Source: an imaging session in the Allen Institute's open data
# The same film lands on different neurons: a sliding response in mouse visual cortex

When this mouse watched the same film twenty times, its visual cortex gave a somewhat different answer each time. A neuron would respond strongly to a scene on one viewing and ignore it on the next. Such variability is often put down to noise or arousal. Here a part of it had a simple geometry: the pattern of activity slid back and forth across the cortex, by tens of micrometres, and stayed displaced for seconds.

The likeliest cause is that the mouse moved its eyes. No eye measurements were available, so this remains an inference from the neurons. The sliding nevertheless shows how the circuit is arranged. Cells 200 to 320 µm deep responded precisely and were easily thrown by a displacement. Cells nearer the surface were less precise and more tolerant. The sparse cells of layer 1, at the very top, followed the film only weakly and the animal's own movements most closely.

## The circuit and the experiment

Primary visual cortex holds a map of the retina. Each neuron responds to a small region of the image, its receptive field, and neighbouring neurons cover roughly neighbouring regions. Input from the thalamus arrives mainly in layer 4 and passes up to layers 2 and 3, where most cells are excitatory. Above them lies layer 1, whose few neurons are inhibitory and sit among fibres from other brain areas.

The mouse was a female, five and a half months old, whose neurons expressed the calcium indicator jGCaMP8s, concentrated in their cell bodies. The genetic label does not separate excitatory from inhibitory cells. A two-photon microscope imaged a column 400 µm wide at eight depths, from 40 to 320 µm, almost eleven times a second. It yielded 2,959 cells. Of these, 36 lay at 40 µm, in layer 1, about a third of them with only faint signals, and 119 lay at its lower border. The other 2,804, called the deeper cells here, lay in layers 2 and 3 and perhaps the top of layer 4.

The session belongs to a study of learning but was itself passive, with no task or reward. The head-fixed mouse watched films for 76 minutes. Fifty-five were shown once each. Midway, one 81-second film played twenty times in a row. The mouse stood on a wheel but ran forward only 4% of the time. Mostly she sat, with frequent twitches and occasional longer bouts of shuffling or walking.

The basic responses were as expected. Some 99% of cells followed the repeated film better than chance, but individually they were unreliable: the median correlation between two viewings was about 0.2. Together they were precise. The population's activity on a single viewing identified the right 0.3-second moment, out of 270, on 83% of occasions.

## One hidden variable changes which cells respond

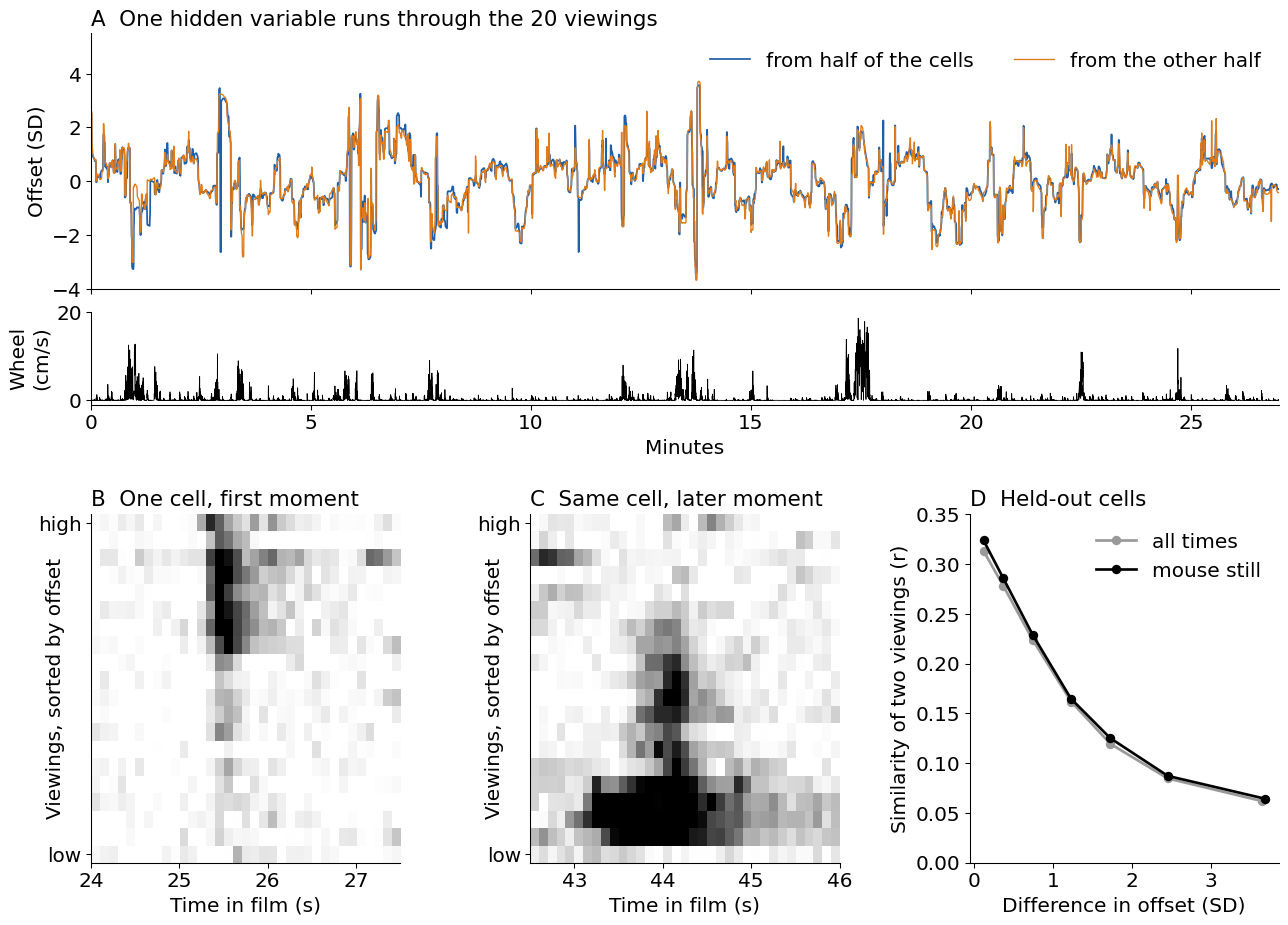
At any point in the film, the twenty viewings could be placed along a line, with neighbours on the line recruiting similar sets of cells. I call the position on this line the offset, and give it in standard deviations (SD) of its own variation. It was shared through the column. Two separate sets of about 1,400 cells, at interleaved depths, gave nearly the same time course, with a correlation of 0.94 (panel A). The offset tended to hold a value and then jump. Its correlation with its own past was 0.62 after 3 seconds, 0.35 after 10, and near zero after 20.

The offset read from one set of cells predicted the behaviour of the other (panel D). With the mouse sitting still, the fifth of viewing pairs closest in offset had population patterns that correlated at 0.32. The most distant fifth reached only 0.09, although the screen showed the same picture. An offset read three seconds earlier still separated them, at 0.30 against 0.12.

The offset did not simply turn cells up or down. Panels B and C show a particularly clear cell, with darker shading for stronger activity and the viewings sorted by the other cells' offset. It answered one scene when the offset was high, and another when it was low. A change in excitability, or a cell slipping out of focus, should affect both responses in the same direction.

Across the deeper cells, the film alone predicted 16.4% of the variance in activity on held-out viewings. Letting each cell's response to each scene depend on the offset raised this to 21.0%, and helped for 98% of cells. Treating the offset as a volume control gave only 16.8%, and putting wheel movement in its place gave 16.9%. Letting each cell rise and fall with overall population activity, a rough stand-in for arousal, gave about 19%, and this gain was largely separate from the offset's. The offset was thus the strongest single influence tested after the film itself, although it had the advantage of being fitted to the neurons. Most of a single cell's variance, which includes measurement noise, remained unexplained.

## The pattern slides across the cortex

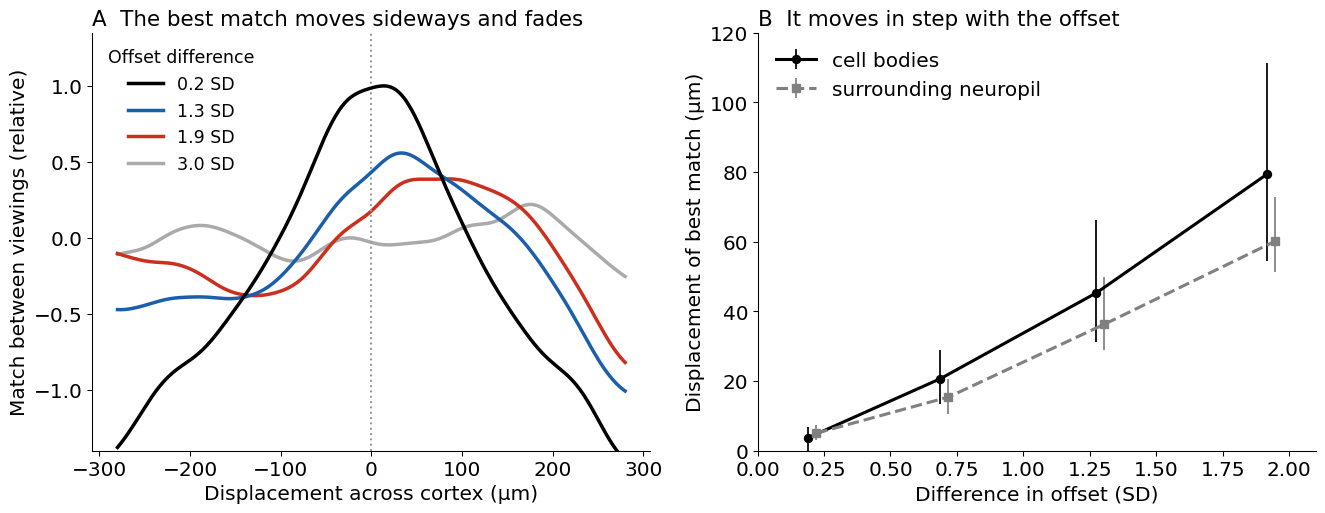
The offset was defined without reference to where any cell lay, yet it turned out to describe a displacement in space. Each scene evokes a faint, coarse pattern of more and less active regions. When two viewings had nearly the same offset, their patterns matched best in the same place. When the offsets differed, the best match moved sideways, along one consistent axis, and grew weaker (panel A).

The displacement grew roughly in proportion to the difference: about 20 µm at 0.7 SD, 45 µm at 1.3 SD and 80 µm at 1.9 SD (panel B, with 95% intervals). By 3 SD the match was too faint to locate. The neuropil, the background glow around the cell bodies, shifted similarly, and the cells' shift survived removal of that background. It was just as large when the mouse was still, and ran the same way in each third of the film, although its size varied about twofold. Offsets assigned to the wrong viewings gave 15 µm or less in place of the 45. Slippage of the tissue cannot account for it, because the cells, only about 10 µm wide, kept their places and went on responding. The activity passed from some cells to others.

A retinal map should behave this way when the eye turns. The image moves across the retina, and each feature falls on the receptive fields of cells a little further along. Other work shows that head-fixed mice make rapid eye movements, almost entirely horizontal, which accompany attempts to turn the head (Zahler and colleagues, eLife, 2021). That would explain the single axis and the jumps. It also fits their timing: the 84 clear jumps occurred at 9.0 per minute during long movement bouts and 2.3 per minute otherwise. Two thirds nevertheless fell outside those bouts, and nearly a third came with the wheel still, so a quiet wheel did not guarantee a steady response.

The cortex was very sensitive to this displacement. A shift of about 40 µm, roughly four cell widths, went with a halving of the similarity between two viewings. Probably this is because neighbouring neurons share a rough location but prefer different fine features. A small image shift would then barely move the coarse pattern while replacing many of the active cells.

Two things limit this reading. The orientation of the retinal map was not measured, so I cannot confirm that the axis corresponds to horizontal gaze. The offset was also not wholly independent of the animal's state, correlating weakly with layer 1 activity (about 0.2 in magnitude). Some of it may reflect other shared fluctuations.

## Tolerance of displacement grows towards the surface

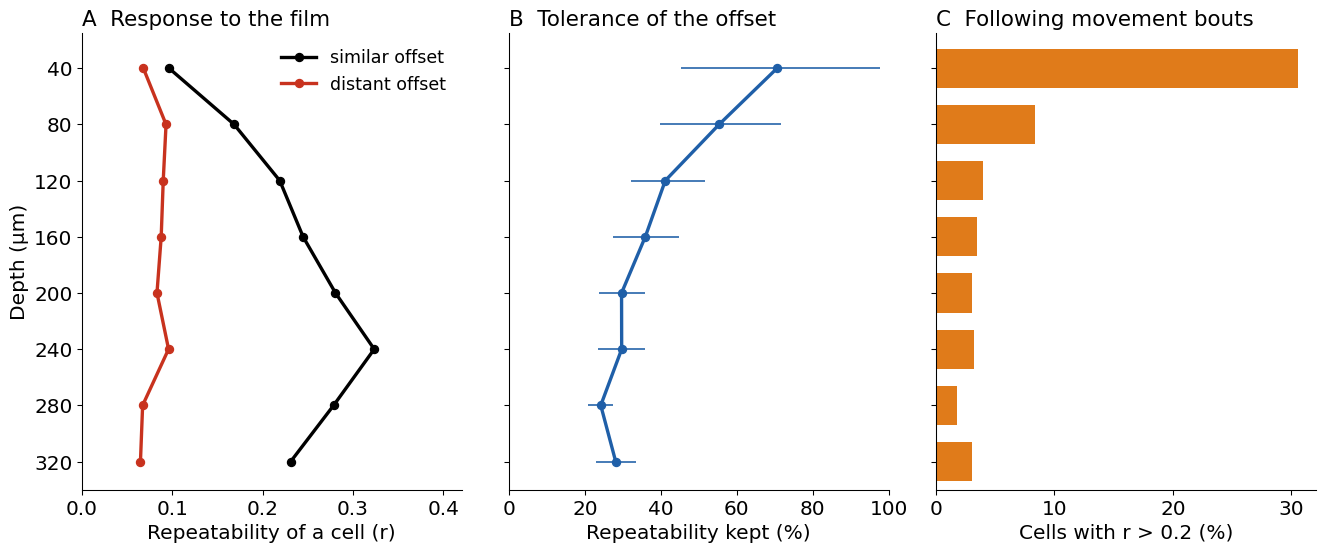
The offset mattered much more at some depths than at others. On viewings with similar offsets, cells at 240 µm were the most repeatable, with a mean correlation of 0.32, against 0.22 at 120 µm and 0.10 in layer 1 (panel A). On viewings with distant offsets, more than 1.6 SD apart, that advantage vanished. Every depth fell to between about 0.07 and 0.10.

The share of repeatability that survived therefore rose towards the surface (panel B, with 95% intervals). It was 24 to 30% between 200 and 320 µm, 41% at 120 µm and 55% at 80 µm. Layer 1 had few cells and little repeatability to lose, so its share could lie anywhere from 45 to 98% and was not reliably higher than that at 80 µm. The gradient beneath it is firmer: cells at 120 µm were more tolerant than cells at 280 µm in all 18 consecutive segments of the film. The difference held among cells of similar reliability, among cells with similarly fast calcium signals, and after removal of the neuropil signal.

Every depth thus carried a similar small response that did not depend on the offset, and the lower cells added a large one that did. This made them better reporters of the film. A hundred cells at 240 µm identified the right moment 49% of the time, against 30% for a hundred at 120 µm.

A plausible mechanism is pooling. Cells near the thalamic input may inherit receptive fields that demand light and dark in exact places. Cells above may sum several such inputs and so respond to a feature over a wider range of positions, as in the classical scheme of simple and complex cells. Alternatively, upper cells may just prefer coarser features, which change less when shifted. Receptive fields were not mapped, so the session cannot decide between these.

## Movement recruits layer 1 most strongly

The mouse made 40 movement bouts longer than five seconds, which filled a tenth of the session. During them, estimated firing in layer 1 rose to 2.7 times its level in quiet rest, compared with 1.6 times in the deeper cells. Of the 36 layer 1 cells, 28 were significantly excited and one was suppressed. The deeper population was more divided, with 44% excited and 11% suppressed. Layer 1 was not blind, since 78% of its cells also followed the film to some degree.

Close tracking of the bouts, meaning a correlation above 0.2, occurred in 31% of layer 1 cells but only 3% of deeper cells (panel C above). Among the few deeper cells with sustained rather than bursty activity, which may be inhibitory too, the share was a quarter or more. The contrast may therefore be partly one of cell class rather than of layer.

Other work has found that inhibitory cell types in the upper layers of visual cortex differ systematically in how they follow running and arousal, with several types more active during running (Bugeon and colleagues, Nature, 2022). Acetylcholine and long-range cortical input are likely drivers. In auditory cortex, one class of layer 1 cell is known to inhibit the upper dendrites of excitatory neurons (Abs and colleagues, Neuron, 2018). My guess is that the layer 1 cells seen here regulate those dendrites according to what the animal is doing, with little regard for visual detail. Their molecular types are unknown.

The extra activity did not make the film easier to read from the population. The right moment was identified 78% of the time during bouts and 84% during stillness. But bouts also took the offset further from its usual value, and accuracy fell from 89% within 1 SD of that value to under 50% beyond 2 SD. With the offset near its usual value, bouts were about as good as stillness, both close to 90%. Movement may therefore leave vision intact while changing where the animal looks. This comparison is only suggestive, since any unusual response will tend to be read as an unusual offset.

## A twitch sends a burst through the column

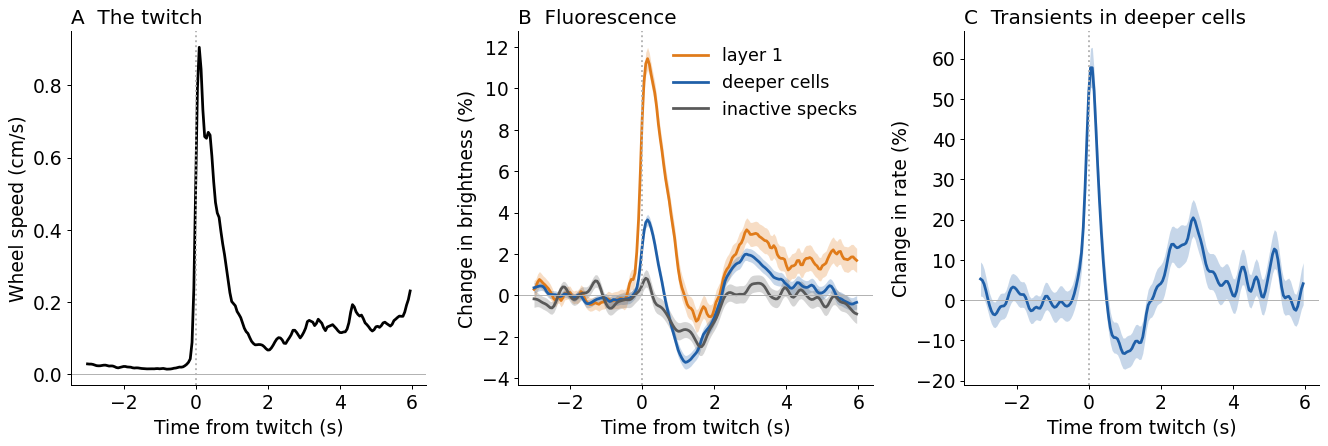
Much smaller movements also reached the cortex. The mouse made 266 isolated twitches, typically lasting half a second and moving the wheel by 4 mm in total. They did not cluster at particular points in the film. Layer 1 cells brightened by 11% and deeper cells by nearly 4%, both peaking about 0.15 seconds after the wheel began to move. The rise was already half complete at that onset. Any lead of layer 1 over the deeper cells was shorter than one imaging frame.

In the half second around the onset, deeper cells produced 41% more calcium transients, the sharp rises that mark bursts of spikes (95% interval, 33 to 48%). Twitches significantly excited 23% of deeper cells and 58% of layer 1 cells. Cells that responded to twitches tended also to respond to long bouts, with a rank correlation of 0.61, which suggests a common input. A large survey likewise found responses to fidgets throughout visual cortex, in similar proportions of excitatory cells from layer 2/3 to layer 5 (Ramadan and colleagues, eNeuro, 2022). Layer 1 was not part of that comparison, and here it stands apart.

The burst seems distinct from the sliding. Only 7% of twitches during the repeated film came within a second of a jump in offset, against 9% expected by chance. Its early start points to a signal issued along with the movement command, although the body may stir before the wheel does.

After the burst, transients fell 12% below baseline at around one second, then rebounded to an average of 13% above it at around three. This looks like inhibition followed by release, but it is probably partly optical. Eighteen bright specks near the surface, which showed no clear activity of their own, barely changed during the burst and then dimmed by about 2%. Dimming of that order would hide about half of the missing transients. The probable cause is widening blood vessels absorbing light, an effect documented with indicators that do not report activity (Yogesh and colleagues, eLife, 2025). The burst is neural, but the size of any true pause is uncertain.

## Twenty viewings leave little trace

Over seconds, responses were brief. A switch to a new film lifted estimated firing 47% above its average at 0.2 seconds, and the excess was gone within about a second. Adaptation could produce this, but so could the drop in image change after a cut.

Over minutes, the cells showed little sign of tiring of the film. The last five viewings evoked 99% as many transients as the first five. Estimated firing was 11% lower, but the mouse moved more early on, one early viewing was unusually active, and there was no steady decline. The part of the response locked to the film was no larger on the first viewing than on the rest. Deeper cells averaged 1.8 transients per minute during the opening run of films shown once, about 2.05 during the repeated film and 1.95 during the closing run. Different content could conceal a modest effect, but repetition brought no obvious suppression. A plausible reason is that each scene returned only every 81 seconds, long enough for short-term adaptation to recover.

The pattern was also stable. Viewings one or two repeats apart correlated at 0.200, and viewings 20 to 26 minutes apart at 0.197. Among still periods with matched offsets and scenes, similarity did fall slightly over that span, from 0.31 to 0.29. This hints at a slow drift beneath the sliding, although the overall trend after allowing for the offset was not significant.

Responses to films are known to drift over weeks (Marks and Goard, Nature Communications, 2021), and changes in behaviour can contribute to apparent drift (Sadeh and Clopath, eLife, 2022). In this one mouse, a displacement lasting seconds changed the responding population far more than 25 minutes of repeated experience did. If the same cells respond differently on another day, a change in where the animal looks will have to be excluded before the difference is credited to learning.

